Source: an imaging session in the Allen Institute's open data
# A motor cortex neuron fades out of a brain-computer interface, and the water keeps coming

For 23 minutes, the brightness of one neuron in a mouse's motor cortex was supposed to decide whether she got a drink. At first the cell produced large bursts that swept a water spout to her mouth, sometimes within two seconds. Then its signal faded, along with those of the 15 other cells being watched. Yet the spout still arrived on two of every three trials in the last third of the session.

What kept it moving was a signal common to the whole patch of cortex, helped by the flicker of the measurement itself. The session shows no clear learning. It does separate two layers of cortical activity that are normally mixed: the bursts of particular cells and their partners, and a shared tide that rises when a trial starts and is low during long drinks and while the water is left waiting.

## The circuit and the task

The cells lay 125 µm deep in primary motor cortex, in the upper part of layer 2/3, in a six-month-old female mouse. Her excitatory neurons made the calcium indicator GCaMP6m, which brightens when a cell fires. Their cell bodies sit in neuropil, a dense felt of axons and dendrites from many other neurons, and this glows too. A two-photon microscope read the brightness of 16 small windows, each about 12.5 µm across and placed on a cell by the experimenter, 19 times a second. Every window collected both cell and neuropil.

One neuron, the conditioned cell, controlled the spout. Each trial began with the spout pulling back and a tone. Whenever the cell's window was brighter than a threshold, set near its median brightness before the task, the spout stepped forward about 0.1 s later. The brighter the window, the faster the steps. If 21 steps, about 6 mm, were completed within 10 s, the trial was a success and the next lick released water. After a reward, the rig waited for the window to dim, and the next tone followed 2 s later. The spout arrived on 69 of 92 trials. About 200 s of activity recorded before the task serve as a comparison.

Mice usually learn this task within minutes. In the study that describes it, the conditioned cell's activity grew 2.2-fold by trial 40, success rates rose, and most surrounding neurons changed little (Daie and colleagues, 2026, bioRxiv preprint). How much training this mouse had received is unknown.

Below, activity is given as a percentage of a window's baseline brightness, and changes as percentage points. The "shared signal" is the median across the windows, and is probably mostly neuropil. A cell's "own signal" is the part of its activity that the shared signal does not explain.

## The cells' own signals faded while the shared signal held

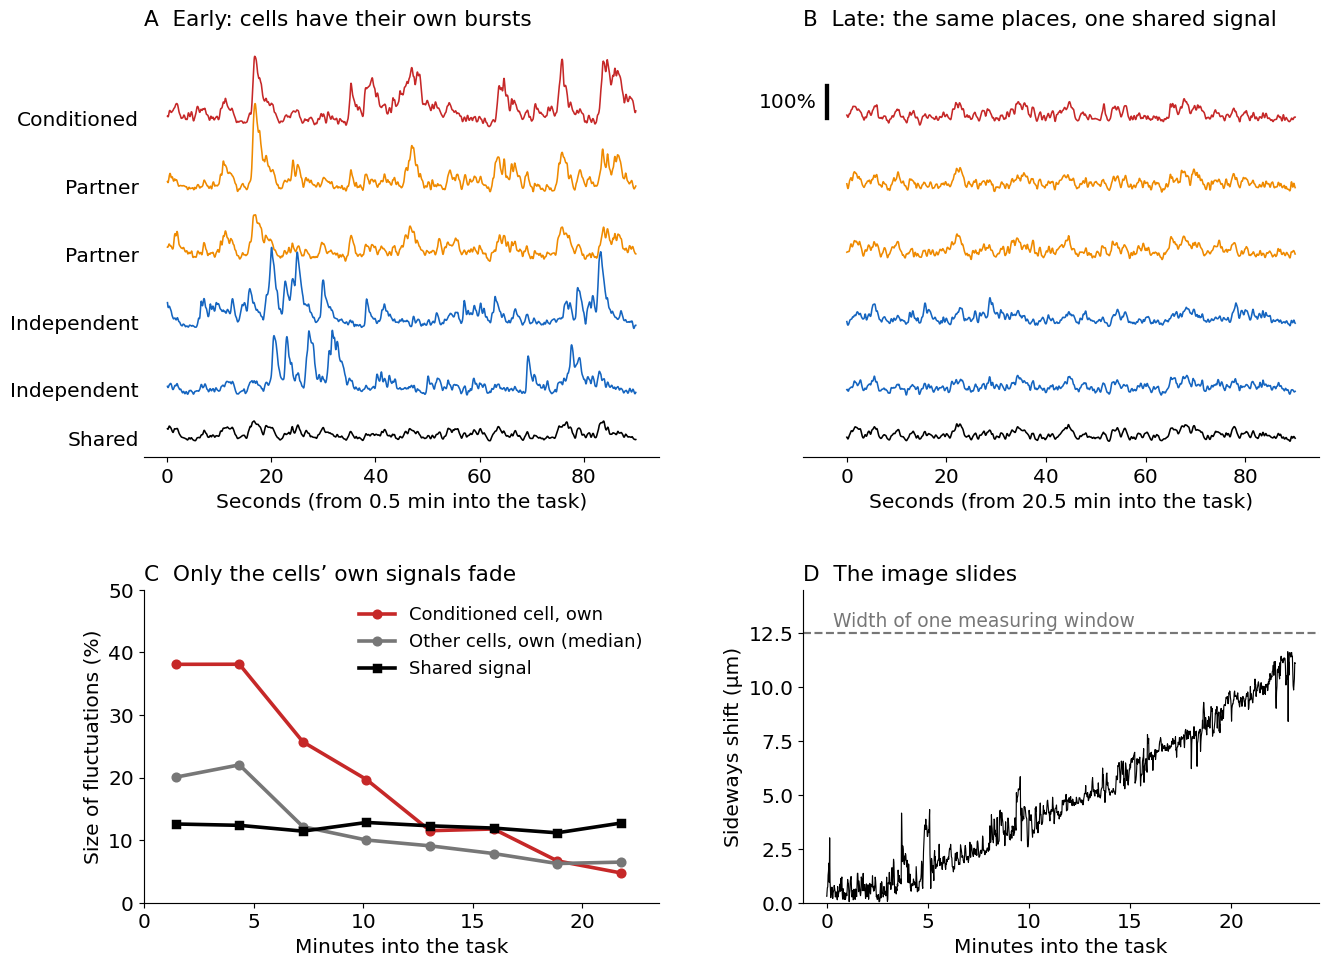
Early in the task, the cells were individuals, each with bursts that most of the others lacked (panel A). Twenty minutes later the same windows carried nearly the same trace (panel B). The conditioned cell doubled its brightness in 31 separate bursts during the first third of the trials, in 10 during the middle third, and just once during the last. Its own fluctuations, measured as a standard deviation, shrank from 36% to 8%.

The loss was general. All 16 cells had smaller own signals in the last third than in the first, with a median of 42% of the original size remaining. The shared signal did not change: its fluctuations were 12% before the task and 12% in each third (panel C). As a result, the average correlation between two windows climbed from 0.32 to 0.71. The shared signal's part in the conditioned window's variance, leaving aside fast noise, grew from a quarter to three quarters.

This looks like a circuit becoming synchronised, but the likelier cause is that the cell bodies slipped out of their windows. The image slid sideways by 11 µm during the task, almost the width of a window (panel D). Baseline brightness halved in one window and rose by about a quarter in others, as expected when different tissue moves into view and unlike uniform bleaching. Neuropil would be indifferent to such a shift. In visual cortex, its fluctuations are coherent over at least 200 µm and far more alike from place to place than those of cell bodies (Lee and colleagues, 2017, Frontiers in Neural Circuits).

This explanation is not certain. In the published task the conditioned window is moved to follow the brain, and the records do not say whether that happened here. The conditioned cell had lost half its own signal by ten minutes, when the slide was only about 4 µm. Also, the way each window's brightness responded to brief displacements did not reliably predict its slow change. A shift in focus may have contributed, although the estimated depth changed by only about 2 µm, and so may a real fall in bursting. Whichever it was, the conditioned cell had largely stopped contributing to the signal that moved the spout.

## The shared signal and noise were enough to earn water

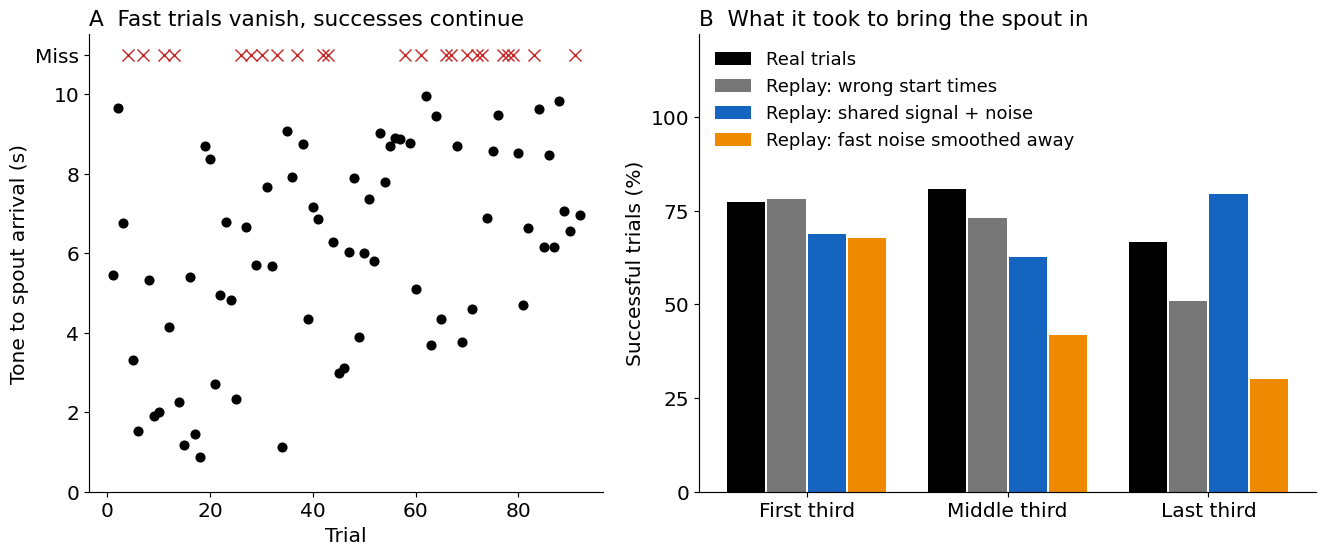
The fading cost the mouse speed more than success. The spout arrived on 24 of 31 trials in the first third, 25 of 31 in the second and 20 of 30 in the last, with no significant trend. Its median travel time grew from 4.9 s to about 7 s. Arrivals within 3 s of the tone numbered nine, then two, then none (panel A).

The link from brightness to spout is simple enough to replay. Fed the conditioned cell's real signal, a copy of the rule with one fitted speed setting gives the right outcome on 91 of 92 trials. It can then show what other signals would have achieved (panel B).

Take a stand-in with no bursts of its own: the other windows' shared signal, enlarged by a fifth to match its late strength in the conditioned window, plus noise of the measured size. It succeeds on about 65 of the 92 trials. That is close to the real 69, although the stand-in never arrives within 3 s. The cell's bursts were needed for fast trials, but hardly for slow ones.

The reason lies in where the threshold sat. Late in the session it was about 10% above the window's baseline. The window averaged about 14% above baseline, and random frame-to-frame flicker, presumably photon noise, was about 12%. The window was above threshold half the time. Upward flickers advanced the spout, and downward flickers never pulled it back, so the rule worked as a ratchet. Without noise, the stand-in succeeds on only about 20 trials. Held flat at its average level, with noise added, it succeeds on 48.

The real signal tells the same story. Smoothing away its fastest flicker lowers the replayed successes in the first third only from 24 to 21. In the last third it lowers them from 20 to 9, and adding artificial noise restores them. The window's baseline had also crept about 4% upward, towards the fixed threshold. Without that creep, only 12 of the last 30 replayed trials succeed.

## The conditioned cell showed little sign of timing its bursts

A neuron under the animal's control might be expected to be most active when activity pays, in the seconds after the tone. This cell showed little such preference. Replays that begin 10 to 60 s away from the true trial starts still succeed on 62 trials on average, with a chance range of 54 to 71. The true starts give 68, an advantage at the edge of chance (p from 0.03 to 0.10, depending on the speed setting). The comparison is a blunt one, because trials filled nearly half the session.

In the first third, while the cell was clearly visible, wrong starts and true starts both give 24 successes. The fast early trials are no exception, since wrong starts produce as many fast arrivals. The advantage for the true starts comes mostly from the last third, 20 against 15, and by then the window mostly reported the shared signal. Weak timing at the outset may be by design, as Daie and colleagues chose conditioned cells that responded little to the start of a trial. Any later learning would have been hard to see through the fading.

The cell was also capable of the job before it had one. Its activity in the two main recordings before the task would have brought the spout in on 35% and 85% of attempts, and its own fluctuations were as large then as in the early trials. These results do not exclude a general effort to keep the cell active throughout the task. They do show that its ordinary bursting was sufficient. One guess is that a rule which already pays on three trials in four gives the circuit little reason to change.

## The conditioned cell burst together with its existing partners

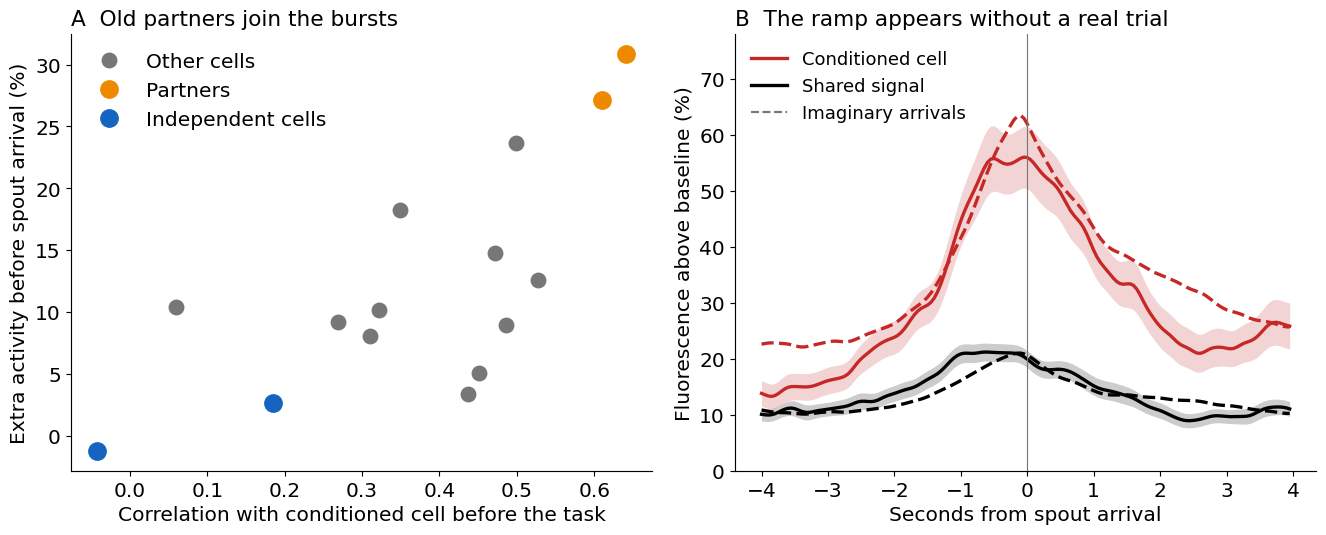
Two other cells in particular tended to burst with the conditioned cell. Before the task their correlations with it were 0.64 and 0.61, and in the first third of the task they were 0.72 and 0.78. This was more than common neuropil: with the shared signal removed, the correlations were still 0.50 and 0.43 before the task, and 0.62 and 0.70 during it. Nor were the windows simply overlapping, because their frame-to-frame noise was almost independent (correlation below 0.1), although a window could have caught a branch of the same neuron. Two other strongly active cells went their own way, with correlations near zero during the early trials.

These earlier relationships predicted who took part in a success (panel A). In the second before the spout arrived on early trials, the conditioned cell was 49 points above its average. Its partners were 31 and 27 points above theirs, a third, more loosely coupled cell was 24 points up, and the two independent cells were within 3 points of their averages. Across all 15 other cells, correlation before the task predicted this rise with a rank correlation of 0.69 (p = 0.004). The pattern of correlations among all 120 pairs also carried over into the early task (r = 0.72).

So the event that earned an early reward was typically a burst in a small group that already existed. Common input or excitatory connections among its members could bind such a group, and this recording cannot tell which. The result fits earlier work, summarised by Daie and colleagues, in which motor cortex largely keeps its correlation structure over the first hour of a new task. Their own experiments show that local connectivity can nonetheless change with learning.

The build-up before arrival resembles a motor command, but the task's rule is enough to produce it (panel B). The spout tends to arrive during a burst, because bursts move it. Over the whole session, the conditioned cell stood 53% above baseline in the second before real arrivals. Before the imaginary arrivals of wrongly started replays, it stood at 54%. The shared signal reached 21% and 19%. Neither showed an extra peak when the spout really came within reach. The partners also rose before early imaginary arrivals, by about 21 points, so their part needs no special recruitment by the task.

## The start of a trial lifted the whole patch

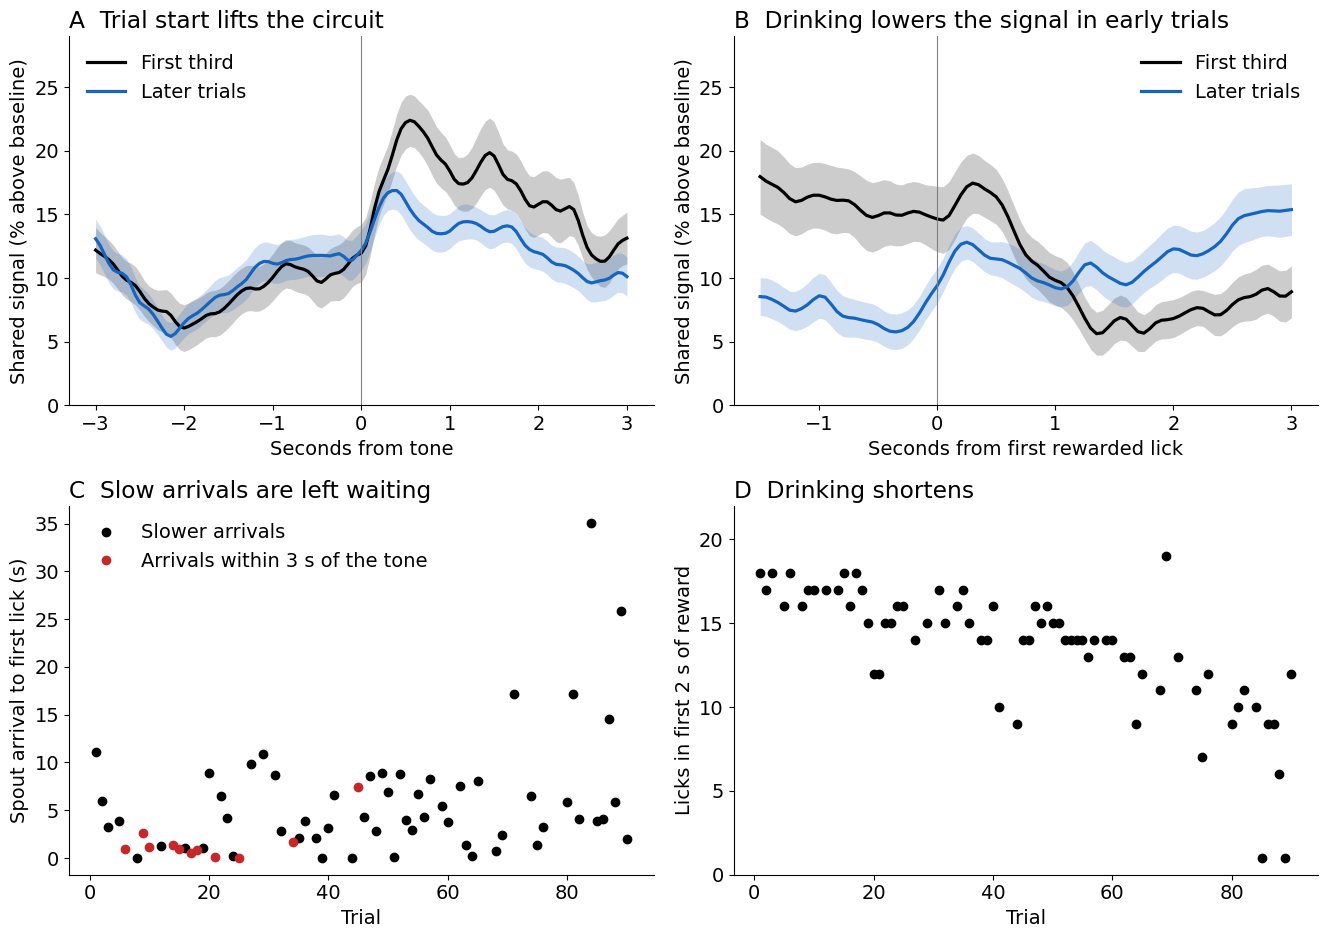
The circuit did register the task. At the start of a trial the shared signal rose by 5.7 points on average, with a standard error of 1.3 (panel A). It reached half its height about 0.2 s after the tone and peaked at about 0.4 s. Thirteen of the 16 windows rose more than they did at random times, including the conditioned cell's, and none fell. Because every window contains neuropil, this need not mean that 13 cells fired.

The rise was clear after successes, at 6.8 points, and uncertain after misses, at 2.6, but those two values did not differ reliably. Part of it is a rebound, because the rig waited for a quiet moment after each reward, which contributes to the dip 2 s before the tone. The same wait applied at arbitrary times yields a rise of about 2 points, too little to explain the step at the tone. A larger rise did not reliably predict a faster trial.

The rise was 9.7 points in the first third and 3.8 afterwards (p = 0.03). This weakening is tentative: it was not steady from trial to trial, and the level reached after the tone did not differ reliably between early and later trials.

The spout began to withdraw 0.15 s before the tone, so the trigger could be either sound, a touch on the whiskers, or the mouse's movement in reply. Brief responses at trial start are common among motor cortex neurons in this task (Daie and colleagues). Here the response is probably a broad alerting or movement-related input.

## The long drinks of early trials quietened the circuit

Licking at nearly nine licks a second is vigorous movement, and one might expect motor cortex to be busy throughout. But once a bout had lasted more than a second, the shared signal averaged only 7.5% above baseline, against 12.1% at nearby times (57 bouts, p < 0.001).

Only in the early trials was this a fall from the level before the drink (panel B). There the signal dropped from 15% before the first rewarded lick to 7% one to two seconds after it, well below the 13% left at the same delay after imaginary arrivals. In later trials it was already at 7% before the lick. The first lick then brought a brief rise of about 5 points (p < 0.001), the bouts were short, and the signal one to two seconds later was an ordinary 10%.

At least six of the 16 windows were significantly dimmer during steady drinking, by up to 13 points, and none was significantly brighter. The conditioned cell did not join the dip, standing at 30% against 27% at nearby times. Licking displaces the brain slightly, but the measured displacement predicts only about a quarter of the fall.

A plausible reading is that this patch is concerned with the limbs or posture more than with the tongue. It would be active as the mouse adjusts herself to start drinking, and quiet while she holds still to continue. This is a guess, as her body was not filmed.

## The circuit was quiet while the water waited

The mouse often left the spout untouched after it had arrived. No tone announced its arrival, and the reward remained available until she licked. Her median delay was 1.3 s in the first third and about 4 s thereafter, with one wait of 35 s (panel C). That change followed the loss of fast trials. She collected arrivals within 3 s of the tone after a median of 1.0 s, and slower arrivals after 4.1 s, in the first third as well as later. Her drinking also shortened, from a median of 16.5 licks in the first two seconds of a reward to 10 (panel D). Rewards fell from 3.6 to 2.2 a minute between the first and last thirds.

During the 31 waits longer than 4 s, the cortex was unusually quiet. Once the activity that delivered the spout had passed, the shared signal averaged 7.9%, against 11.3% over matched stretches after imaginary arrivals (p = 0.003). The brain was also physically stiller, moving about 0.28 µm between readings taken a second apart, against 0.42 µm at other times. The waits look like idleness, although preparation confined to a few cells would not show in the shared signal.

Across the session, the shared signal rose and fell modestly with these small brain movements (r = 0.34), which are an indirect sign of the animal moving. That accounts for only about a tenth of its variance, as does displacement of the image, so these coarse readings leave most of it unexplained. Movement-related activity is known to be widespread in the mouse brain (Wang and colleagues, 2025, Nature Neuroscience), and fidgeting and arousal are a reasonable guess at its source.

Satiety is the simplest explanation for the shorter drinks and for the five waits of more than 14 s, all in the last third. The ordinary delays may have another cause. A spout creeping in may be harder to notice than one swept in by a burst, or an attentive spell may have produced both the fast trials and the prompt licks. One session in one mouse cannot separate these. What it does show is that a steady success rate can outlast the single-neuron signal it is meant to measure.

